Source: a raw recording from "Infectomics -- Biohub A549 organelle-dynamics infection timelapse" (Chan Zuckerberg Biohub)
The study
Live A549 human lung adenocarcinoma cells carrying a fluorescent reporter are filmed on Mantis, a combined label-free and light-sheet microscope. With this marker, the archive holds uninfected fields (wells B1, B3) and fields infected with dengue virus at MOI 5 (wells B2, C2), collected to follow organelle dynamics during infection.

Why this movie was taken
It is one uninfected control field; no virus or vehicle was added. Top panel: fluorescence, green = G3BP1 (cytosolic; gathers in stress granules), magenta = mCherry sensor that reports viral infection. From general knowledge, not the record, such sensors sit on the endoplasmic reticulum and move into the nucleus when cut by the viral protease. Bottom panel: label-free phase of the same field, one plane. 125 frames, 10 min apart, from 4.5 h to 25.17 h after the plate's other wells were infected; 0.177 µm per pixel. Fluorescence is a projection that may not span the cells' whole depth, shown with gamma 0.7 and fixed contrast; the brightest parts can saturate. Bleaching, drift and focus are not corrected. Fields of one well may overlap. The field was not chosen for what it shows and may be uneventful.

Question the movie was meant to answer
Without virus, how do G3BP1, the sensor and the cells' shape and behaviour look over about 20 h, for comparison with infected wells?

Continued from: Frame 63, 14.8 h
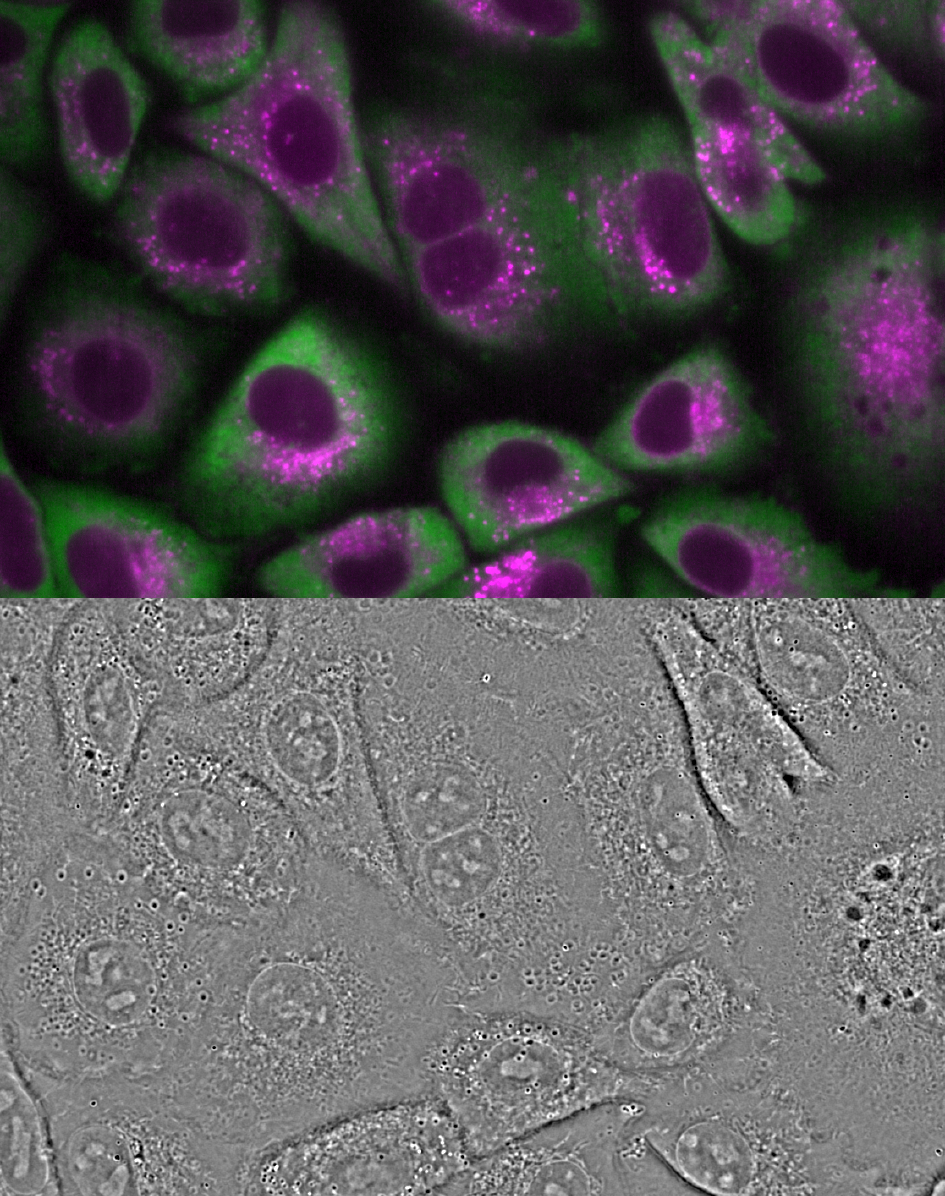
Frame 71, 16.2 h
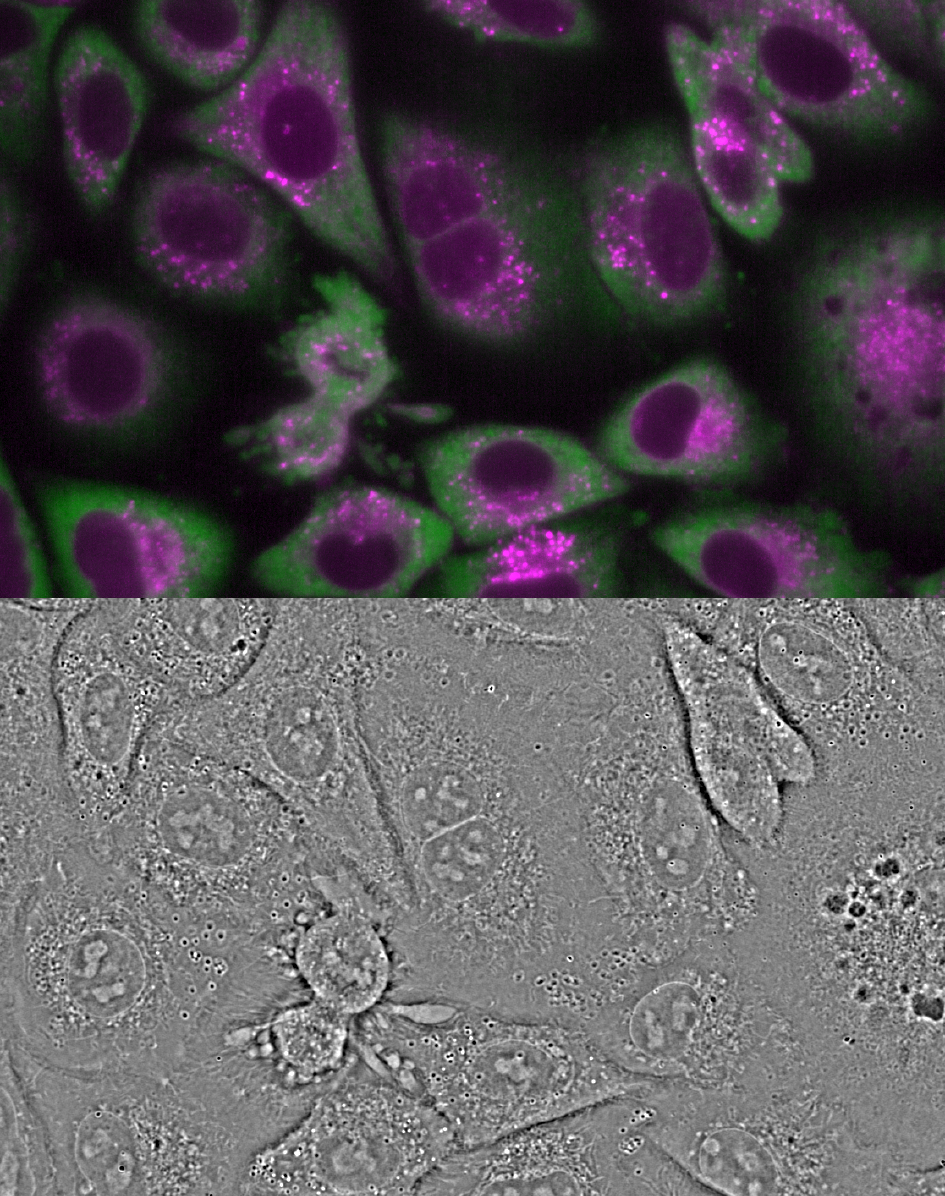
The strongly G3BP1-positive centre-left cell passes from intact nucleus to furrowing in roughly 40 minutes. Its nucleus still excludes G3BP1 at 15.5 h, but by 15.7 h both reporters blur into it, so the envelope has broken down. By 15.8 h the cell has already rounded on retraction fibres, and a G3BP1-poor bar, probably the chromosome plate, crosses it. Sensor puncta lie on both sides of the plate, mostly on one by 16.0 h, yet both halves hold some by 16.2 h. A waist now separates the halves, which already push ragged lobes outward, again showing adhesion returning before separation is complete. The loss of its nuclear notch at 14.8 h may therefore have been an early sign of preparation for mitosis.

In the lower cell of the compact upper-right pair, the nucleus is distinct again, with puncta between the sisters' nuclei, so overlap or depth explains its earlier blur better than mitosis.

The central nuclei stay pressed together, and the large cell keeps its vacuoles. G3BP1 forms no clear granules; diffuse interphase nuclear sensor stays at baseline.

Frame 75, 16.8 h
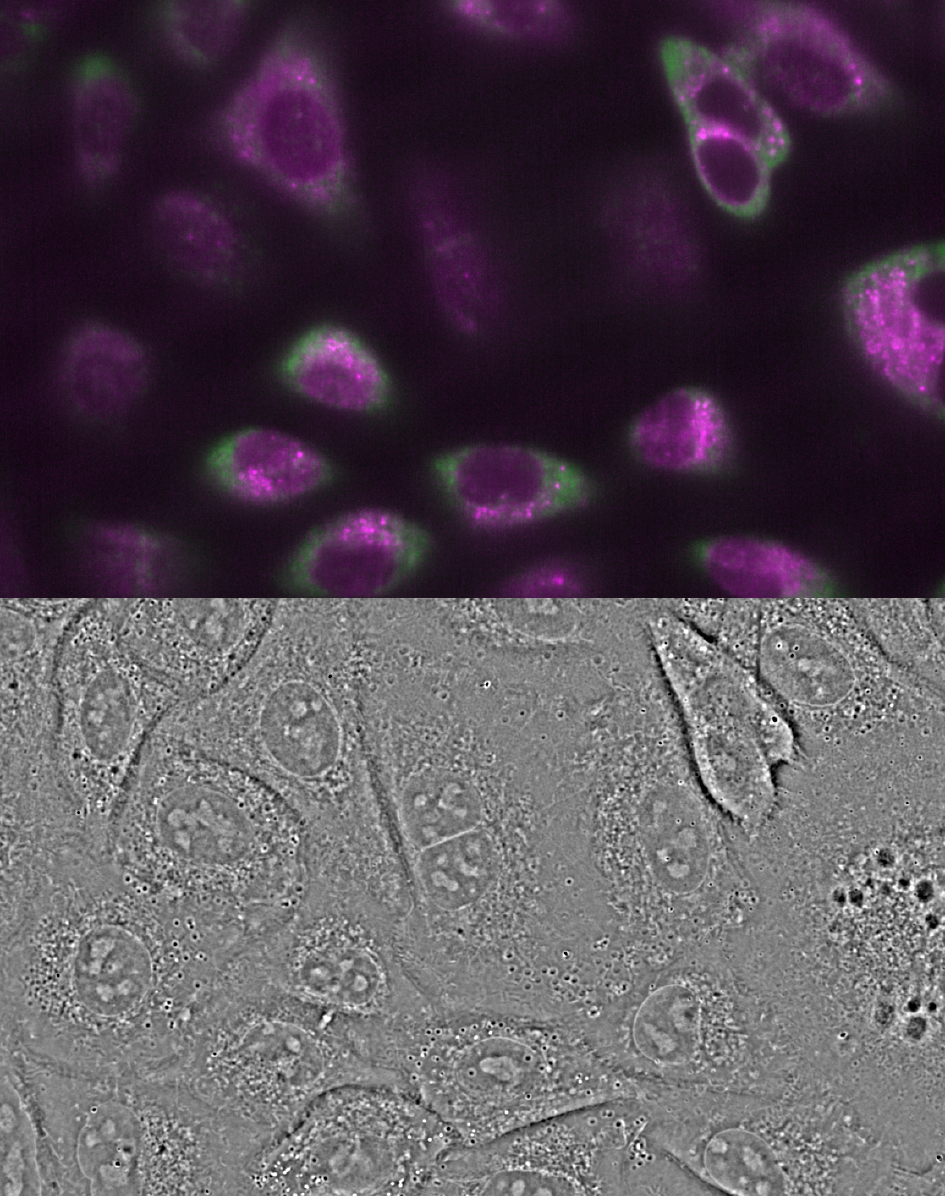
The centre-left cell completes division, and its daughters rebuild interphase form quickly. By 16.3 h they have separated and flattened, replacing their ragged lobes with broad G3BP1-filled edges. Both nuclei exclude G3BP1 by 16.5 h, and nucleoli are clear in phase by 16.8 h, so rRNA production is probably resuming. A refractile knot between them is probably a midbody, with abscission pending.

The upper nucleus becomes a smooth oval. The lower one keeps a side lobe, with puncta packed into the cleft, through 16.7 h; slow reshaping is likely, though a micronucleus is possible. Puncta end up mainly on the sides away from the sister, a further mirrored pair.

At 16.8 h fluorescence samples a higher plane: flat cells fade while phase barely changes, so their apparently nuclear sensor is not translocation. The compact pair and vacuolated cell stay bright, showing they stand tall. The latter's vacuoles persist in phase without matching holes, so they probably lie lower. No clear G3BP1 granules form.

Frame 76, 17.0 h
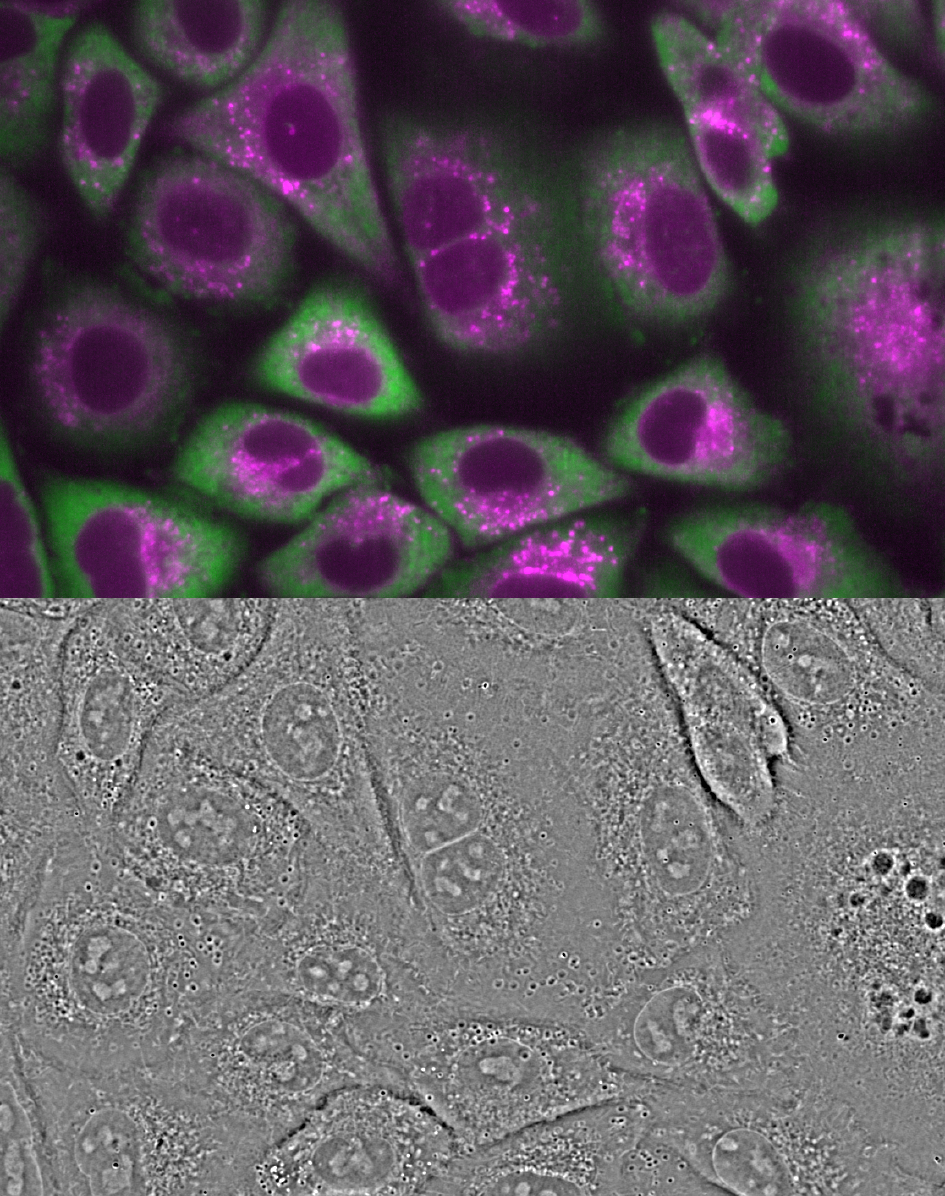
The cells' architecture is essentially unchanged over these 10 minutes. Broad G3BP1-filled cytoplasm and G3BP1-free nuclei reappear across the sheet at once while phase outlines hold still, so fluorescence has returned to a lower plane. This supports the depth explanation for 16.8 h and argues against sensor translocation.

The lower daughter of the centre-left division still has its nuclear side lobe, so its apparent loss at 16.8 h was also depth. Sensor puncta fill a deep cleft between the lobe and the main nucleus. The lobe is several micrometres wide, large for a micronucleus, which favours a deeply lobed nucleus. The refractile knot between the sisters is no longer clear; abscission is possible, but one frame cannot separate it from movement out of focus.

In the probable binucleate cell, puncta line the slit between the nuclei. The large cell's lower vacuole cluster again matches gaps in both reporters, supporting its low position. G3BP1 forms no clear granules.

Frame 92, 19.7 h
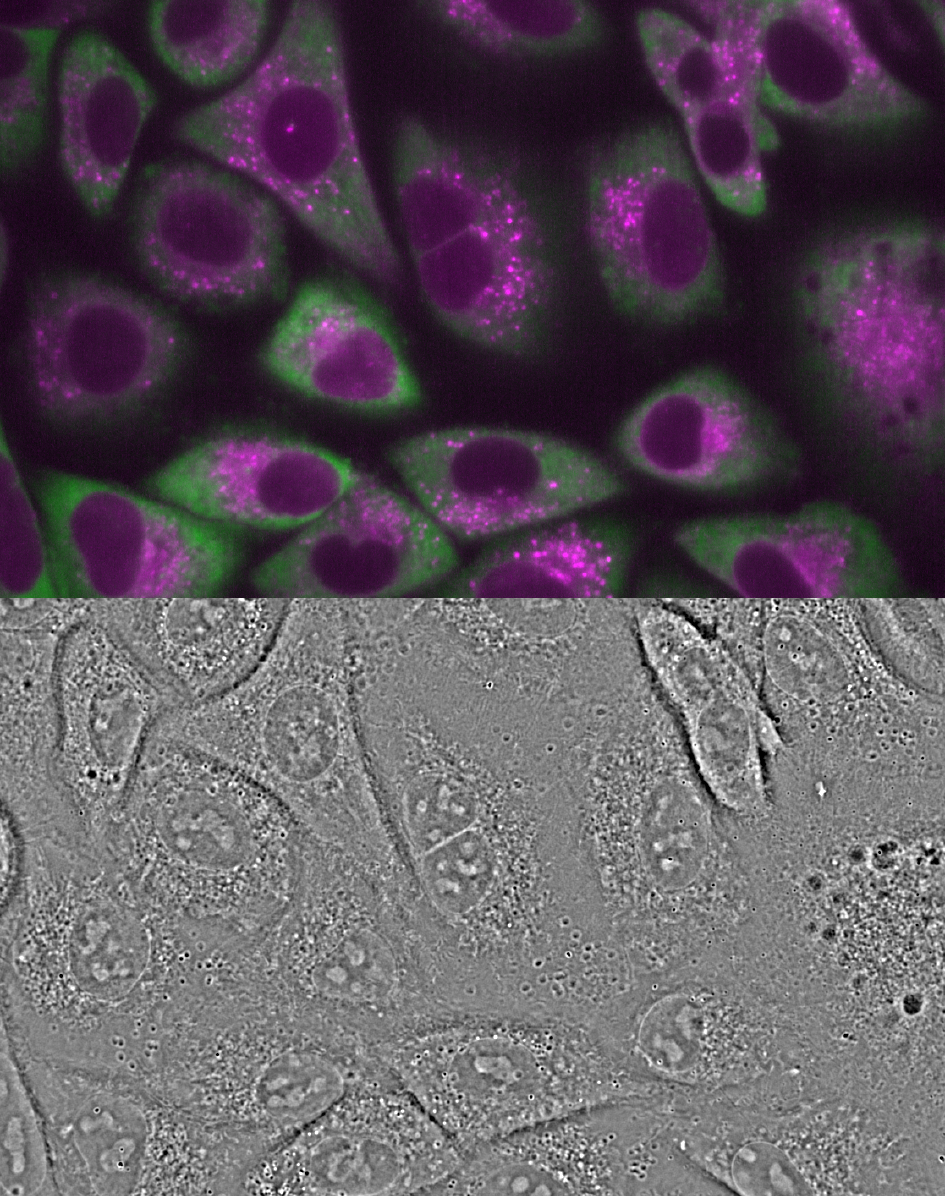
The recent centre-left daughters settle into interphase and repolarise. The refractile knot between them is visible again at 17.2–17.3 h and then lost from 17.5 h, so abscission probably occurs around then. The lower one's deep nuclear cleft is gone by 17.3 h, leaving one oval nucleus, so the side lobe was part of the nucleus rather than a micronucleus. Its nucleus then shifts to the cell's right end while puncta fill the longer G3BP1-rich side opposite. The upper sister's nucleus also ends up lower right of its puncta, so the mirrored pattern gives way to a parallel one. The centrosomes and microtubules have probably reoriented, as in other polarising cells.

In the probable binucleate cell, puncta leave the slit and collect on the right flank, but the nuclei stay pressed together.

The large cell's vacuoles shrink by about 18.3 h, refill by 18.8–19.2 h, then reduce again to fewer, uneven compartments by 19.7 h, extending the fill-and-empty cycle.

No division is evident. G3BP1 forms no clear granules. Brighter diffuse nuclear sensor in the upper sister comes and goes with depth, but the tapering cell's intranuclear focus becomes compact and reaches about six times its nucleoplasm.

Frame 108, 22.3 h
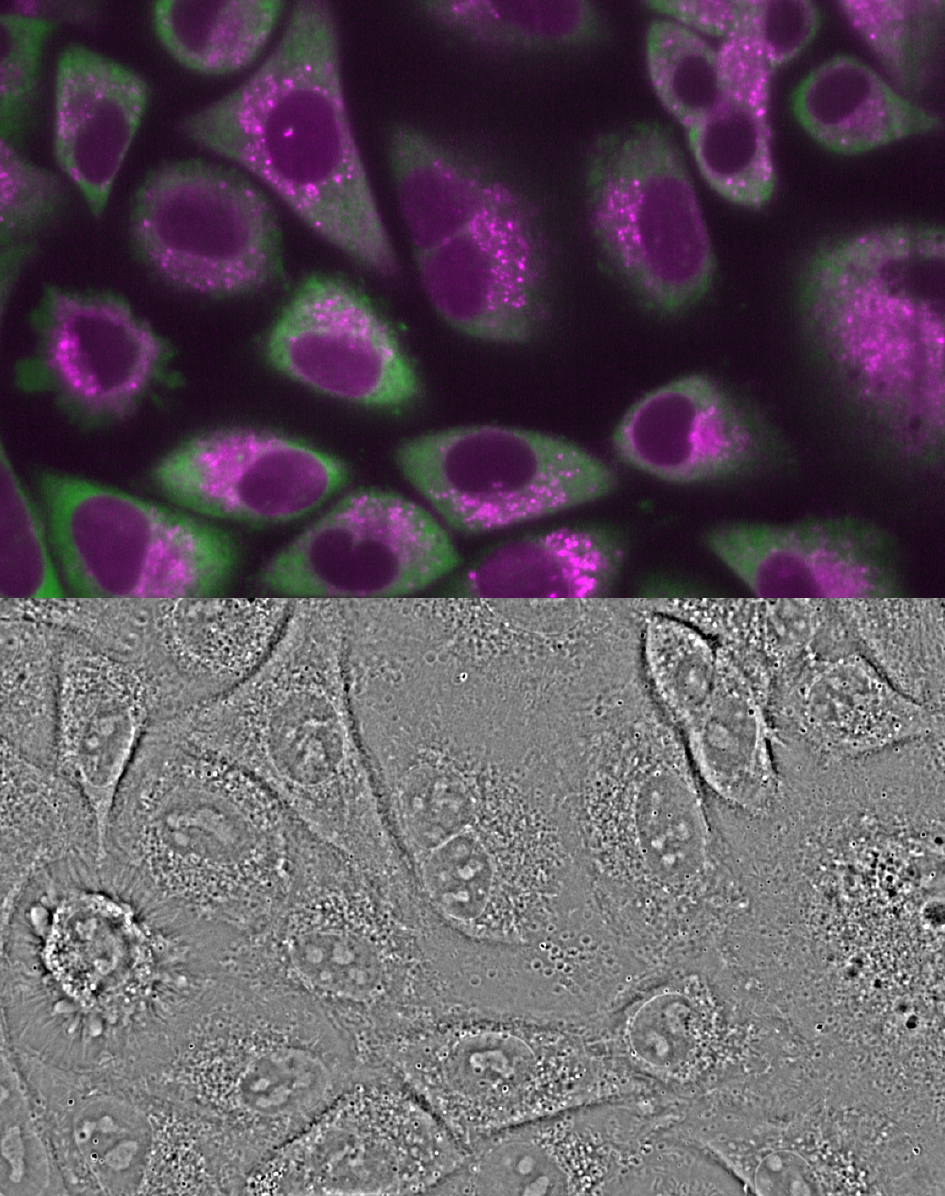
One large flat cell at the sheet's left margin abruptly contracts, and this contraction differs from the earlier mitoses. It is still spread with clear nucleoli at 22.2 h; ten minutes later it has shrunk onto a wide halo of retraction fibres, blebbing G3BP1-filled, sensor-poor lobes. Its sensor puncta pack around a smaller nucleus that still excludes G3BP1, whereas earlier cells mixed both reporters through the nuclear space as they rounded. Strong actomyosin contraction is likely. Early apoptosis is plausible, but mitotic entry is not excluded. Death here would be virus-independent.

The cell right of the compact pair divides. It reaches a metaphase-like stage by 21.0 h, with a G3BP1-rich, sensor-poor spindle region; anaphase and a furrow are clear at 21.2 h, and two daughters have separated by 21.3 h. Most of its sensor lies toward the upper pole and goes to the upper daughter, so the puncta are shared unequally. The lower daughter stays round at first, then its nucleus enlarges and it spreads an angular outline by 22.3 h.

The large cell's vacuoles dwindle after 21.0 h to small, irregular compartments. The central nuclei stay pressed together. G3BP1 forms no clear granules.

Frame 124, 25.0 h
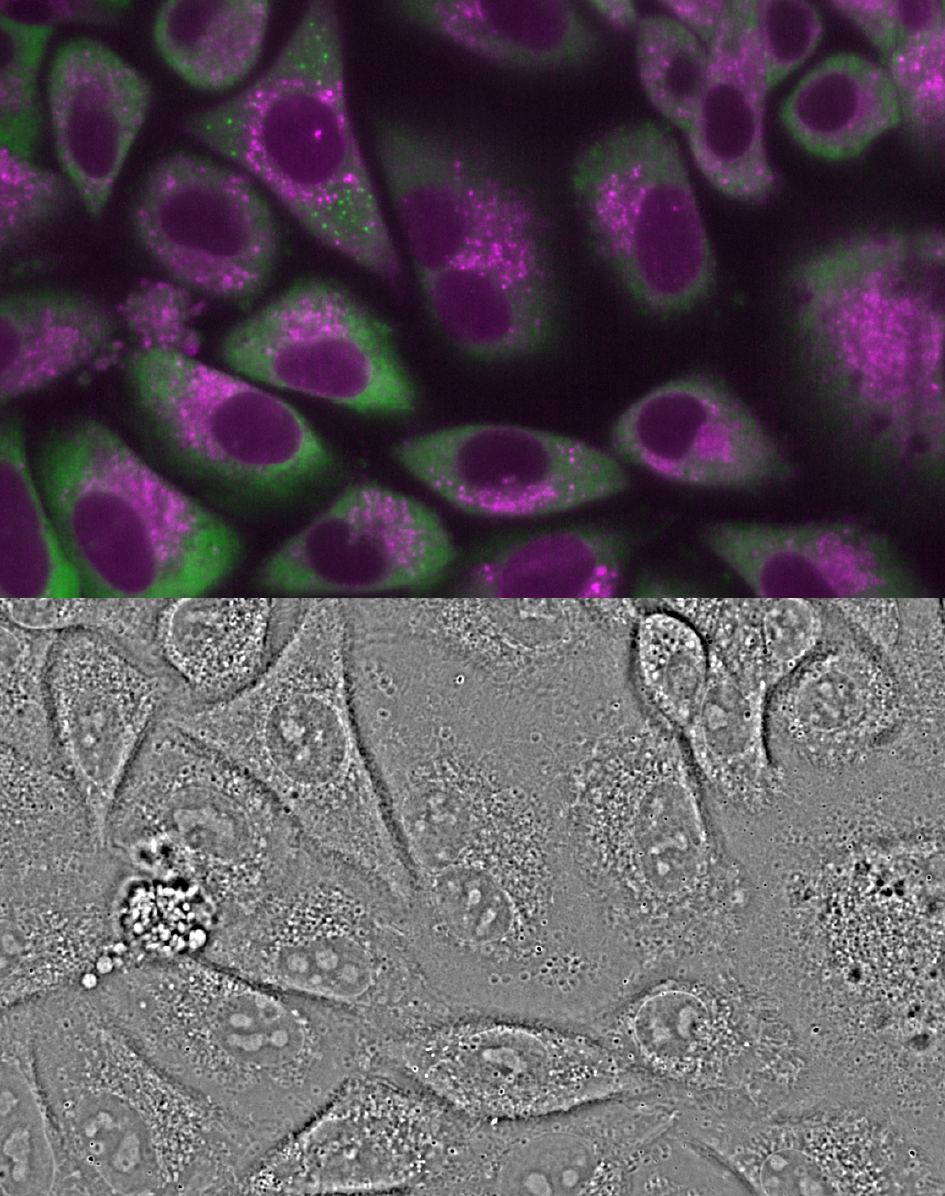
The contracted cell at the sheet's left margin dies, and its neighbours close the gap. At 22.5 h it throws out large G3BP1-filled blebs, and by 22.7 h it has broken into tightly clustered, refractile bodies. That favours apoptosis, probably caspase and actomyosin driven, and rules out the mitotic entry I left open. G3BP1 and sensor are unequally partitioned among the fragments, so death also redistributes both reporters without virus. By 24.2 h a cell from the left margin and the lower centre-left sister have spread into the space. The debris shifts toward the sheet's interior, though no engulfment is seen.

G3BP1 now forms convincing foci for the first time, in the large triangular cell. A few dots appear in its lower arm by 23.5–23.7 h, the other arms gain them by 23.8–24.0 h, and about 20 are present from 24.2 h. They persist in cytoplasm, mostly separate from sensor puncta. They are probably stress granules; the cell stays spread, its neighbours lack them, and the trigger is unknown. Uninfected cells can therefore form such foci.

Puncta wedge between the two central nuclei with no visible border, further supporting one binucleate cell.

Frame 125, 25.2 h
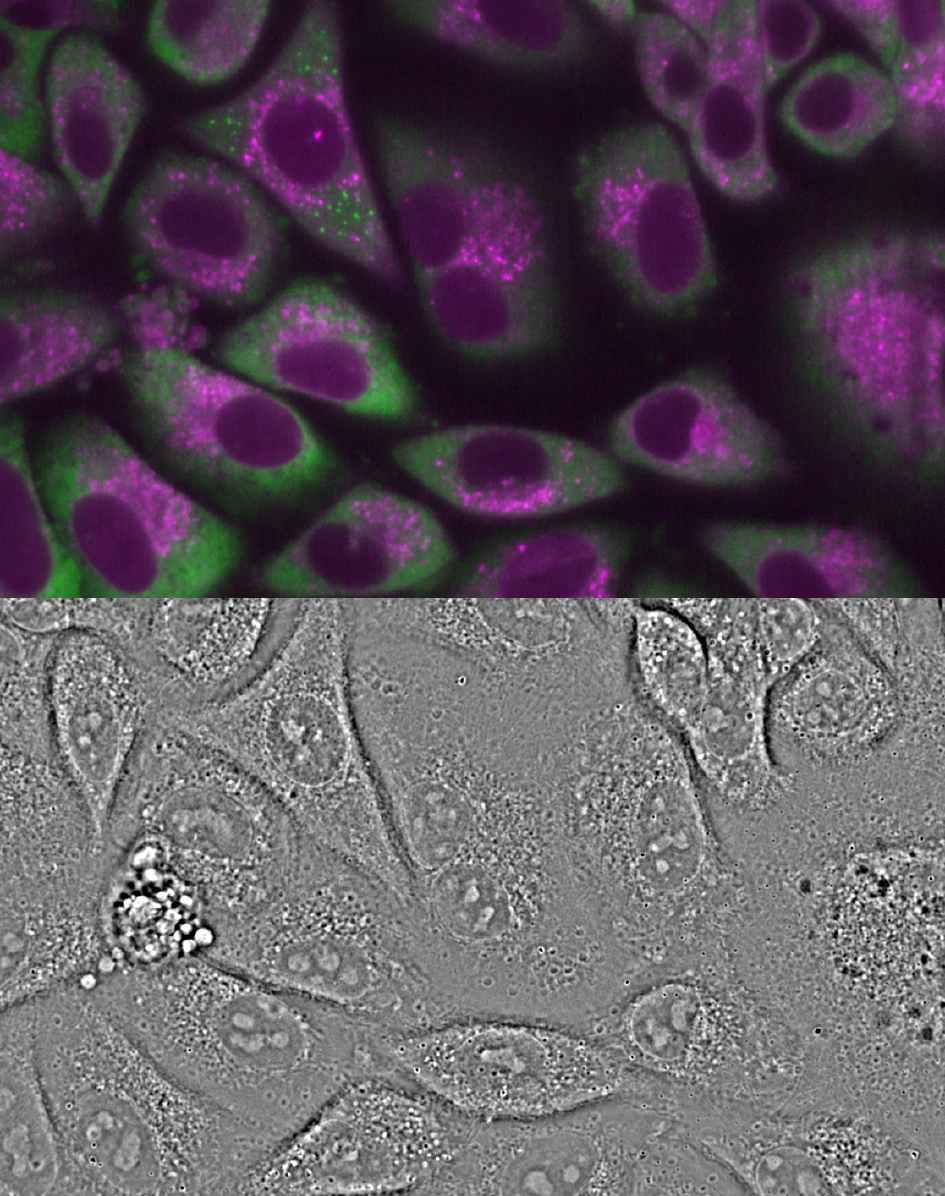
The triangular cell keeps its G3BP1 foci to the end of the recording. About 20 to 25 sharp dots remain around its nucleus, still mostly separate from sensor puncta, though their arrangement shifts. They have now lasted about 1.5 h in a spread cell with clear nucleoli, which fits a sustained, sublethal stress response in one cell. Without an RNA marker or a test of translation, reporter aggregation remains possible. The same nucleus still holds its compact sensor focus, so this cell may be prone to aggregating its reporters. Neighbours keep G3BP1 diffuse, so the trigger is probably specific to that cell.

The apoptotic remnant loosens slightly. Its bodies shift against one another and several show sensor around dimmer interiors, as membrane-bound fragments would, but no neighbour is seen engulfing them.

Otherwise the sheet is unchanged: the paired central nuclei stay together with puncta beside them, the large cell keeps only small vacuoles, and other interphase nuclei hold baseline sensor. Mitosis, death, vacuolation and rare G3BP1 foci therefore all occur without virus, and infected wells must be judged against them.

